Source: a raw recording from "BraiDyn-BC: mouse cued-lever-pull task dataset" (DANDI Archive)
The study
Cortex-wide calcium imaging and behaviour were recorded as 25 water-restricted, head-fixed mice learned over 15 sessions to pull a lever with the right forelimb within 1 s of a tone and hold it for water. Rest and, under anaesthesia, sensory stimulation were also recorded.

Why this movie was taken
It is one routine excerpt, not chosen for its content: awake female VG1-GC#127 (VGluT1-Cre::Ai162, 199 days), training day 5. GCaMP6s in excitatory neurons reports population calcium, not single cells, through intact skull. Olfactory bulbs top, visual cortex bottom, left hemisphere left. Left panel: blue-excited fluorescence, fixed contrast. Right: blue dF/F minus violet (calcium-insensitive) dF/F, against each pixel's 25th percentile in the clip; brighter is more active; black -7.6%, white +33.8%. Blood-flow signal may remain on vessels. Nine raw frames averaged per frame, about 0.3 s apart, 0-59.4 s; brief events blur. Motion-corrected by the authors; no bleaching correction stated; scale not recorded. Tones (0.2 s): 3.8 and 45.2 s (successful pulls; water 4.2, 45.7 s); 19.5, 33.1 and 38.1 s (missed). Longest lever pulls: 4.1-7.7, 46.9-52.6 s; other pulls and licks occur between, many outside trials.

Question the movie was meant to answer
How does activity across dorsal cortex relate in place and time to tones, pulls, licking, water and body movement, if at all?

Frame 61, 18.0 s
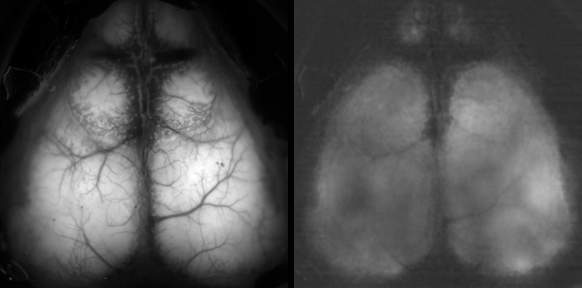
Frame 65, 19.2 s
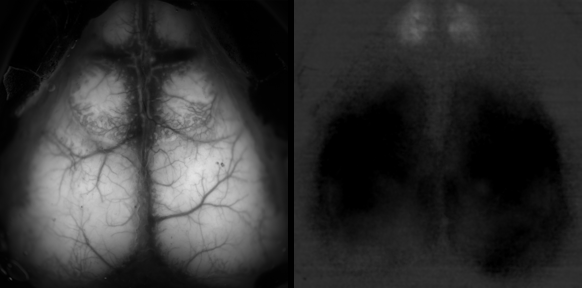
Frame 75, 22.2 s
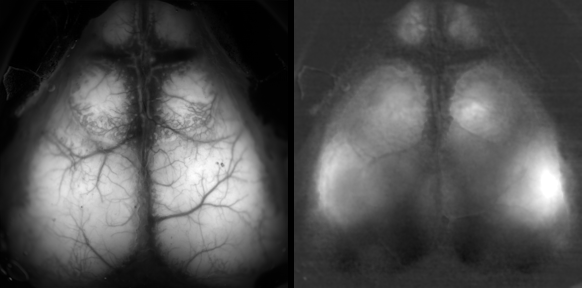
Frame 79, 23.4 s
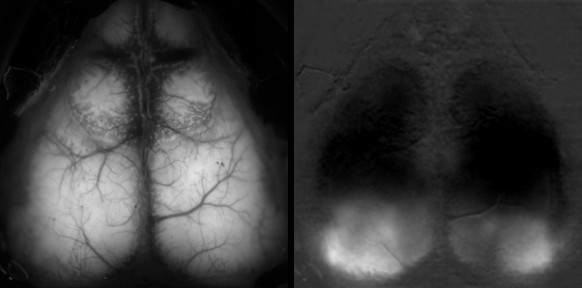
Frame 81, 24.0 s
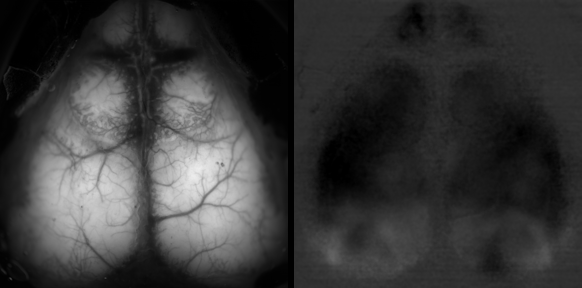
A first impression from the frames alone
Brief cortex-wide surges that end in pauses, clustered in one part of the clip: spontaneous synchrony or interictal-like events of a GCaMP6 line. Excitatory populations of both hemispheres rise within one or two averaged frames and collapse within about a second (near 18.3, 24.3, 27.9, 37.8, 40.5 and 45.6 s), some into deep pauses (19.2, 26.7-27.3, 39.6 s). Raw fluorescence brightens in some, while bulbs and vessels stay dark in most, so they look cortical. Established: some broadly expressing GCaMP6 lines produce brief, large, widespread epileptiform events, and quiet awake mice also show normal synchronous fluctuations. The notes consider only arousal, whisking or preparation. Inference: the abrupt rise, fast fall and following pause make an aberrant-event check worthwhile. The varying layout (limb cortex excluded at 40.5 s, included at 27.9 s) argues against a stereotyped discharge. All lie between about 18 and 46 s and none is evident in the long movement bouts, which also fits a normal quiet state.

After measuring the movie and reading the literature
Brief cortex-wide surges during quieter minutes
In clips from three of four mice, much of the upper brain surface repeatedly brightened together for about half a second, mostly while the mouse was fairly still; normal quiet-state synchrony is the likelier cause, but these averaged movies cannot rule out a seizure-like side effect of the calcium sensor, which the dataset's authors say they looked for and did not see.

The tests that would decide between normal and aberrant synchrony (full-rate widths, LFP, pupil or whisking, a control line) could not be run, so the cause is untested.

What is seen: between two long bouts of licking and pulling, the mouse's cortex swung widely (SD 6.3%, steps up to 25.7%), whereas in the bouts it stayed steady (SD 1.6-3.0%). Eight brief surges stand out, two more than the first reader listed, each raising 85-100% of the cortical surface. Seven of eight fall in low-movement bins. They are in the raw blue signal, with little implied violet change and mostly without the olfactory bulbs, so lamp or blood artefact is unlikely. Averaging blurs them but does not create them. By the same criterion there are 27 events in five of six clips and three of four mice; the fourth mouse has lower amplitudes overall.

Evidence for ordinary quiet-state synchrony: 19 of 27 events occur in low-movement bins against 12.8 expected (p=0.01). Troughs precede 18 of 27 and follow 16 of 27, so the cortex swings both ways and the pause is not specific to afterwards. Layout changes between events, with negative map correlations in four of five clips, and peak amplitudes are continuous. The authors state their animals showed no aberrant short, large events, in a figure I could not see.

Evidence against that reading: antero-lateral cortex, the favoured site of published aberrant events, takes part in 25 of 27, visual cortex in only 11-12. All nine events above 20.5% are brief. The 0.5-0.8 s widths are what a 50-200 ms discharge would look like after this sensor and averaging, so width excludes nothing. The clip's rate, 0.13 Hz, is within the published range. Eight of 27 events are in less quiet bins.

Behaviour explains some events at most. In this clip five of eight surges come at or just before a lick or pull bout, with the window chosen after seeing it; pooled it is 12 of 27 against about 7, and no other clip is significant alone. Events are not fewer during licks and pulls as such (8 of 27, expected 9.0). Whisking is unseen.

I therefore put ordinary synchrony at about 65%, aberrant events at about 18%, and movement or cue responses as the whole account at about 15%. The nearest paper opened is Steinmetz 2017 (PMC5604087); what remains new is only the counts here. Both readings are known kinds of event. A prominence-width plot of the full 30 Hz recordings, with LFP, would decide.

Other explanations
1) Interictal-like GCaMP events (about 18%). For: >10% dF/F, brief, bilateral (left-right r 0.94-0.97), 8 in 59.7 s = 0.13 Hz here, inside the published 0.1-0.5 Hz; antero-lateral cortex in 25 of 27; largest are all brief. Published events too could occasionally reach visual cortex and had no obvious behavioural sign. Against: varied layout (visual exceeds left antero-lateral rise in 12 of 27), continuous amplitudes, troughs before as well as after, authors' negative statement with unseen Fig. S2. Related lines: Slc17a7-Cre;Camk2a-tTA;Ai93 1 of 5 mice, Slc17a7-Cre;Ai95 0 of 7; Ai162 not in that table.
2) Movement- or cue-evoked activation as the whole account (about 15%). For: bout-onset link above; three of eight within 0.5 s of a tone. Against: 15 of 27 have no bout onset in the window, and 18.3 and 27.9 s have neither onset nor tone within 1 s. Whisking and face unseen, so small movements could be missed.
3) Lamp, motion or blood-flow artefact (about 1%): raw blue carries it, implied violet is flat, bulbs mostly excluded.
4) Drowsiness: a variant of the main account, untested.

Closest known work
Nearest: PMC5604087 (Steinmetz 2017, opened). Same: brief, bilateral, >10% dF/F, widespread events at 0.1-0.5 Hz, largest in antero-lateral cortex, found by prominence-width plots. Differs: events there form a distinct cluster with stereotyped shape within a recording, LFP spikes shown, Ai162 not tested.
PMC12307678 (source, opened): says aberrant events absent; variability falls after pull onset in one session.
PMC4699003 (abstract, opened): states that awake quiet idling goes with synchronised UP/DOWN activity and behaviour with desynchronised states; its own data are rat electrical recordings.
PMC5328594 (passages opened): varied spontaneous mesoscale GCaMP6 motifs in awake mice, some with depression before or after activation.
PMC9671502 (passages opened): widefield variance changes seconds before self-initiated pulls, Ai93/Ai94.
PMC11136495 (passages opened): near-global 2-photon synchrony with walking in an example session; line set includes CaMKII-Cre x Ai162.
PMC6086366 (Daigle 2018, Ai162 line paper): not in the open collection, unread.
Left as new: only the counts in these six clips; neither reading is a new kind of phenomenon.

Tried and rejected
Rejected: lamp flash or residual blood signal; a pause specific to afterwards; a universal pre-movement event (12 of 27); avoidance of lick/pull times as such (8 of 27, null 9.0). Withdrawn from my first version: the suggestion that spatial layout argues strongly against the published aberrant type, since antero-lateral cortex takes part in 25 of 27.
Could processing create it? Averaging nine raw frames blurs and widens events but cannot create the rise, which is also in the blue panel. The 25th-percentile baseline shifts values, not timing, and can make ordinary low periods look like negative pauses; black clipping truncates them. Excerpting: 59.4 s clips cannot give a session rate, and the 'one part of the clip' clustering rests on one minute. Not testable: 30 Hz traces, measured violet, LFP, pupil, whisking, controls.

